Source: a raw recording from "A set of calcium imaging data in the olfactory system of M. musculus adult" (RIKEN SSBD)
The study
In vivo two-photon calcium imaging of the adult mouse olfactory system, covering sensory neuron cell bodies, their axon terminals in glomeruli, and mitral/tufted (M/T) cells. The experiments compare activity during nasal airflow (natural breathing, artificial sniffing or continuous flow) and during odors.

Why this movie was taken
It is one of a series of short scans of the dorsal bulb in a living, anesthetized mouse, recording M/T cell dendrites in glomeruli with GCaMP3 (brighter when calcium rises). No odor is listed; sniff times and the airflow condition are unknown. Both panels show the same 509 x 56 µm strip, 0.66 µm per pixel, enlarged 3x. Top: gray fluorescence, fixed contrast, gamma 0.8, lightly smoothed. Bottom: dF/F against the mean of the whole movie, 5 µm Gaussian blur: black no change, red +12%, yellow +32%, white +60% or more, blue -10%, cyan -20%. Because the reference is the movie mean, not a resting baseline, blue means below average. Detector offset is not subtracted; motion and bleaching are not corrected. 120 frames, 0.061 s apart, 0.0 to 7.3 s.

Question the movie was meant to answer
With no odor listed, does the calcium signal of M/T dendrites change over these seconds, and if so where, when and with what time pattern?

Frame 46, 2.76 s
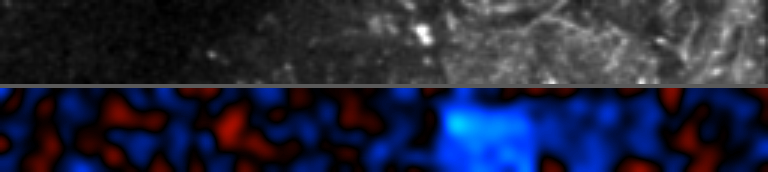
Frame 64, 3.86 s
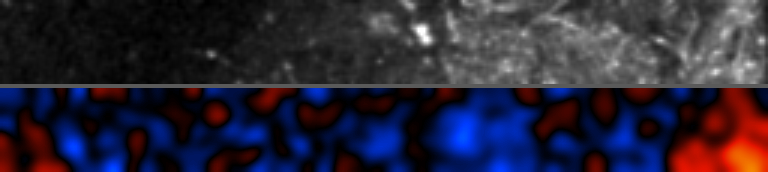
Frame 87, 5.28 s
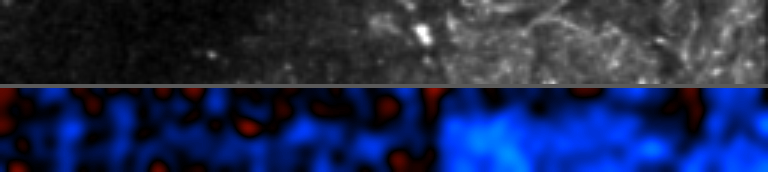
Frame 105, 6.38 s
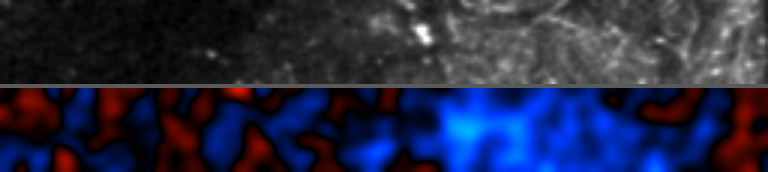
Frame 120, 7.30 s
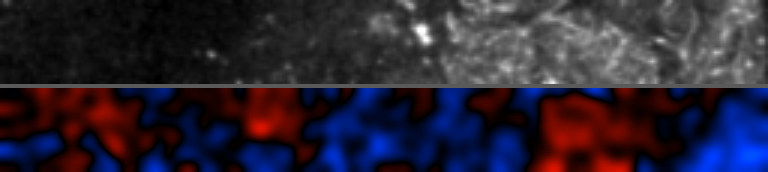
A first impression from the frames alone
Abrupt tuft-wide burst straight out of the neighbour's longest low. Frames: the neighbour is well below average from about 4.4 to 5.3 s, with all three tufts low at 5.28 s. The kymograph then flips to raised along its whole sampled length within about two frames, and it fades by about 5.9 s. At 5.58 s it is high while the first tuft is low. Inference: the whole M/T ensemble of one glomerulus may be recruited together, as in an all-or-none glomerular event or rebound after inhibition; a sensory volley would look the same. Only this burst shows the full low-to-burst sequence. The rise near 7.1 s also follows a low, but with a gap near average.

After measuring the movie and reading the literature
One glomerulus lights up briefly without odor
In an anesthetized mouse given no listed odor, the output-cell dendrites of one olfactory unit brightened together for about half a second after a quiet second, but nothing shows that the quiet spell caused the brightening.

What cannot be tested comes first: there is no breathing record, no imaging of sensory terminals and no drug in this dataset, so the cause of the burst is open. The claim rests on one sequence, in one tuft of three, in one movie of four.

A glomerulus is a ball of tissue where mitral and tufted cell dendrites receive one type of sensory input. This strip crosses three dendritic tufts in an anesthetized mouse with no listed odor. The first reader saw the middle-right tuft go from its longest low straight into a burst and suggested whole-glomerulus recruitment, perhaps a rebound from inhibition.

The event is real. The tuft stays below -5% of the movie mean for 19 frames (4.23-5.33 s), climbs from -10.2% to +12.0% in two frames and is near the mean by frame 97. In the imaged plane 31 of 32 small tiles rise within about one frame, with a sharp border to the neighbour, which is falling. Repeated frames, saturation and sideways motion do not explain it. The averaging reference does exaggerate the low: with the start-of-scan decline fitted it averages -4.5%, although it remains the longest low run.

The rebound reading is weak. Over 12 regions in four movies, one of three long lows is followed by a burst, and 14 of 15 isolated peaks have no such low before them. The 7.1 s burst reaches the same peak (13.1 against 12.8) with no deep low just before. Over 14 peaks the earlier level predicts neither peak nor rise. In its favour, only 2.75% of surrogate traces had so low a level before their largest rise, none of 2,000 matched the rise, and tuft 3 shows a negative relation (r=-0.55, 10 peaks). In 11% of surrogates the largest rise left the longest low by chance.

A shared excitatory surge fits better, as inference. Tuft 1 pulses at 2.72 Hz, within the breathing range reported under anesthesia. Frame 89, the burst's first step, is the most shared up-step of 119 across the three tufts; tuft 2 then continues up alone. Against this, the 7.1 s burst starts at another phase without a shared step, and a dim area also stepped up at frame 89, so stray light may contribute to that step. Whether the drive comes from the nose or from external tufted cells cannot be told.

Spontaneous transients in these tufts without odor are published, most matched by local glutamate transients (PMC8059884), and glomerulus-wide depolarisations are known in slices (PMC8664379). The source paper could not be found. What is left is one clean example of a known kind.

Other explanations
Rebound after local inhibition (about 15%). For: the largest rise leaves the longest low within 2 frames; preceding level is unusually low against surrogates (2.75%); slice mitral cells lower spike threshold after hyperpolarisation (PMC8982644). Against: 1 of 3 long lows in the dataset is followed by a burst and 14 of 15 isolated peaks have no such low before them; over 14 tuft 2 peaks the preceding level does not predict rise (r=-0.21) or peak (r=0.06); surrogates put the largest rise at the exit of the longest low in 11% of cases. Tuft 3 gives r=-0.55 for 10 peaks, in favour of rebound, but picking peaks biases this.
All-or-none event generated inside the glomerulus (about 15%; can overlap with the best explanation). For: whole-tuft rise, peaks 12.8 and 13.1. Against: only two clean events, and peaks of 4-6.5% also occur.
Motion, focus, bleaching, display, repeated frames, blur or the mean reference (under 5% for the burst). The 5 um blur could smooth tile differences in the colour map, but the tiles were measured on the only lightly smoothed gray panel. The reference mean and scan-start decline do exaggerate the low. Only one plane is seen, so 'tuft-wide' means the imaged cross-section.

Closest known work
PMC8059884 (passages opened), the nearest: two-photon imaging of M/T tufts; its Figure 6F caption describes spontaneous transients without odor in one glomerulus, most seen in both glutamate input and calcium (some in only one), and it finds calcium suppression usually goes with reduced glutamate. Same: spontaneous M/T tuft calcium transients. Differs: jRGECO1a, and no low-to-burst sequence in the passages read. Left as new: only this single sequence, whose meaning is untested.
PMC8664379 (opened): slices; stimulating one external tufted cell occasionally evokes a glomerulus-wide long-lasting depolarisation. Evoked and electrical. It cites Carlson 2000 (PMC6772924), which could not be opened.
PMC3166066 (opened): rat bulb units in vivo keep spontaneous and breathing-locked firing after nerve block, so input from the nose may not be required; it cites slow population bursts synchronized with external tufted cells.
PMC8982644 (opened): slice mitral cells fire bursts separated by silent periods; hyperpolarisation lowers threshold. Single cells.
PMC7378796 (opened): breathing-locked calcium in terminals and projection neurons; breathing at 2-4 Hz under anesthesia, as for the 2.7 Hz in tuft 1.
PMC6597857 (opened): clean-air inhalation can excite or suppress M/T cells.
PMC7244196 (opened): slow synchronous ensembles of accessory bulb mitral cells; different structure and far slower.

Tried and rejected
Registration failed once and was redone with a control shift. Bursts locked to one phase of tuft 1's rhythm: no (about 0.9 and 0.58). Preceding level predicts burst size: no in tuft 2; negative in tuft 3 (r=-0.55, 10 peaks). Sweep across the tuft: none beyond about one frame. Loss of tuft 2's small ripple in the low: no. Dark-area dip at frame 87 (-10% of a gray level of 0.026) is under 1% of tuft brightness. Low-to-burst rule applied to 12 regions in 4 movies: 1 of 3 long lows; the rule misses the 7.1 s event, so its counts are conservative near the end of a scan. Surrogates are time-reversible, so their failure to match the rise size may only reflect the fast rise of GCaMP.

